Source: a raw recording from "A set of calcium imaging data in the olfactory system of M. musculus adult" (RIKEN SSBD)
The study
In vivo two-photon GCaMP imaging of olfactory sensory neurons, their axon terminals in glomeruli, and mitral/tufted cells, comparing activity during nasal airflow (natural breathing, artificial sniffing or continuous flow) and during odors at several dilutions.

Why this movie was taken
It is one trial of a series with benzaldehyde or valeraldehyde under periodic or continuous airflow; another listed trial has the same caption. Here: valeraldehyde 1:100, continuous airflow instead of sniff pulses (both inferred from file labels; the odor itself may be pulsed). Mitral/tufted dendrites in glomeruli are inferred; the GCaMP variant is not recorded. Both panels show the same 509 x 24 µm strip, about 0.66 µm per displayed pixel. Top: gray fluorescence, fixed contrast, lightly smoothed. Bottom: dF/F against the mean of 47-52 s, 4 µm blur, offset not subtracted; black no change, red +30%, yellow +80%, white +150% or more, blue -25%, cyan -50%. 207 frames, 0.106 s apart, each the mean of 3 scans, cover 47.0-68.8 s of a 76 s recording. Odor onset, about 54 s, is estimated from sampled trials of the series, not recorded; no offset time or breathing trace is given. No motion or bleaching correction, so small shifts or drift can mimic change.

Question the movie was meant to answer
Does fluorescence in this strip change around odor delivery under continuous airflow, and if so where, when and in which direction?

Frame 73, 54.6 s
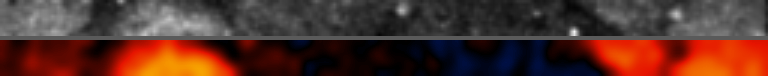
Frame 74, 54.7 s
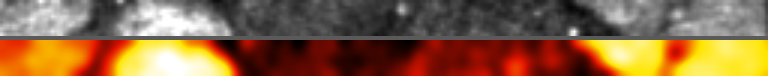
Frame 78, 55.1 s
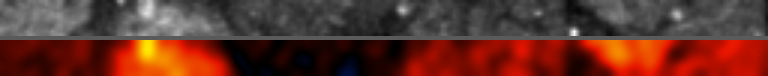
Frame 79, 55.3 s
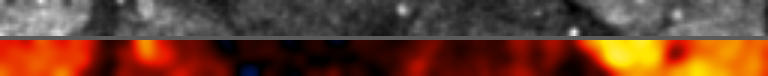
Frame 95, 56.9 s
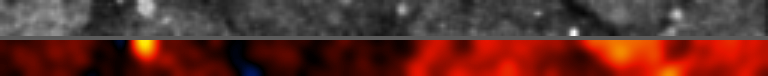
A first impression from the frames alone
Activation order reverses between the first and second cycle, and the strongest starter becomes a delayed, weak follower. Frames: at 54.6 s the rounded glomerulus is already 50-60% up while the brightest resting glomerulus is near 12%. At 55.3 s the brightest one is rising again while the rounded one is still falling. The notes then put the rounded one 0.15-0.2 s behind in each burst, with peaks of >150%, about 90%, about 50%, then a plateau of 30-45%. Inference: pure response loss would shrink the burst without necessarily delaying it. The immediate lag followed by a stable plateau fits quickly adapting sensory axons reaching threshold later, or inhibition that must end first. A downstream reader using glomerular order would then see a different sequence for the same odor from the second cycle on.

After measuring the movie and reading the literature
One glomerulus turns late after the first pulse
In two trials with an odor judged to be pulsed in a steady airstream, one mouse olfactory glomerulus rose with the first group on pulse one, then about 0.2 seconds behind it on all nine later pulses; in one trial with sniff-like airflow it stayed on time.

The tests that would identify the cause (sensory-terminal imaging, GABA block, an odor trace, varied pulse intervals) cannot be run here, so what follows separates a firm timing result from an open mechanism.

Seen. With valeraldehyde in continuous airflow, ten bursts came 0.6 s apart. The rounded glomerulus rose with the far pair in 2 of 2 first bursts, then more than 0.15 s late in 18 of 18 later bursts across two trials; the brightest resting glomerulus and the near member of the far pair were never more than 0.1 s off. The 'reversal' is a 0.03-0.05 s lead over one glomerulus, shorter than a frame, becoming a lag of about 0.2 s. The gradual weakening appears in only one of the two trials.

Could processing have made it? Each frame averages three scans, but simulated delays are recovered to within 0.01 s of one another. The step survives unsaturated pixels, other thresholds, background subtraction and removal of the first burst's decay. Motion and noise are too small. The movie excerpts 47-69 s at a narrow strip, which limits the sample, not the timing.

Context. With periodic airflow and the same odor the glomerulus was late in 0 of 9 later bursts, in one trial. With benzaldehyde in continuous flow it led the strongest responder throughout, although against the weak far glomerulus it drifted later in trial 121. The weak central region also becomes somewhat later in continuous flow. So the effect is clearest in one glomerulus, with hints that lateness is wider.

Untested. Adaptation of a strongly driven input, recovering only when sniff-like flow leaves gaps, explains the odor and flow dependence. Two measurements go against its simplest form: the second burst of trial 124 is still large but fully late, and among later bursts larger ones are later. Inhibition with firing on release fits those better; the glomerulus stays near baseline while neighbours rise and peaks as they begin to fall. But it shows no clear undershoot, and a preceding bump-and-dip is significant in one trial only. I rate the two almost equally.

Known and new. The nearest paper opened, PMC8059884, shows glomerulus-specific adaptation, suppression and latency in mitral/tufted tufts over successive inhalations. What is left is a one-step latency change that periodic airflow did not show. The likely source, Iwata et al. 2017, was not accessible and may plot these trials. Whether downstream neurons use the altered order is untested.

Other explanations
(1) Inhibition recruited from pulse 1 suppresses B while A, E and F are active, and B fires on release; about 38%. FOR: B is flat while they rise and peaks as they begin to fall; full lag despite a large burst 2; A is pushed below baseline in each benzaldehyde burst, so phasic suppression of unknown origin occurs in this field. AGAINST: no clear dip below baseline in B; a bump-then-dip is significant in 125 (p = 0.003) but not 124 (p = 0.11); strong neighbours do not delay B in 127.
(2) Odor-off or receptor-level response of sensory neurons; about 12%. FOR: B peaks near the end of the others' activity. AGAINST: its rise starts at about 0.15 s, before they clearly fall; no odor trace.
(3) Delivery: residual odor or flow reaching B's receptor zone late from pulse 2; about 8%. AGAINST: A, E and F keep exact timing.
(4) Artefact; about 2%. Saturation, threshold, decay overlap, diffuse background, motion and noise tests all leave the step. Diffuse signal is not negligible (late C 0.057 vs B 0.15-0.16), but subtracting it changes no conclusion.

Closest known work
Nearest, PMC8059884 (opened, passages): iGluSnFR and calcium in M/T glomerular tufts; glomerulus-specific latencies, and adapting, facilitating or suppressive changes over successive inhalations that decorrelate the population pattern. Same: glomerulus- and odor-specific change over repeated sampling. Left as new: a one-step latency change from burst 1 to 2 and its absence under periodic airflow, in one glomerulus; the passages read quantify amplitude change and averaged latency.
PMC8578712 (opened, passages): glutamate blockers weaken M/T-side calcium responses and delay them by about 255 ms. Same: weakening with a large delay. Differs: drug-induced.
PMC3578271 (opened, passages): OFF and inhibited juxtaglomerular cells in mouse. Differs: 2 s pulses, no switch from ON to late.
PMC9925048 (opened, passages): locust sensory neurons; at 0.5 s intervals excitatory responses adapt while offset responses grow. Differs: insect, separate neuron-odor pairs.
PMC6397951 (opened, passages): about 150 ms glomerulus-related onset spread in juxtaglomerular cells; not cycle-dependent.
PMC7378796 (opened, passages): M/T phase shifts with odor and brain state; cites Iwata 2017 for phase advance with airflow frequency.
PMC6397952, PMC3610170, PMC6597857, PMC8127944 (opened, passages): history, sniff or plume dependence; no such switch in what I read.

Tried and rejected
Rejected as causes: noise or small-amplitude bias (maximum null lag 0.122 s); decay of burst 1 (direct subtraction); cycle-1 saturation (unsaturated pixels); choice of threshold; diffuse background or bleed-through from A (subtraction); motion and repeated frames; two structures in the ROI; frame averaging (true delays of 0, 0.1 and 0.2 s recovered with a common +0.053 s offset and a spread of 0.009 s); run-down (127 is later by file number). Not upheld: 'strongest' by dF/F; gradual decline as a rule; 'weaker, so later'; bump-then-dip as proof of inhibition (1 of 2 trials). Subtracting C from B in benzaldehyde trials is meaningless because C responds strongly there. A further search for OFF responses was refused.

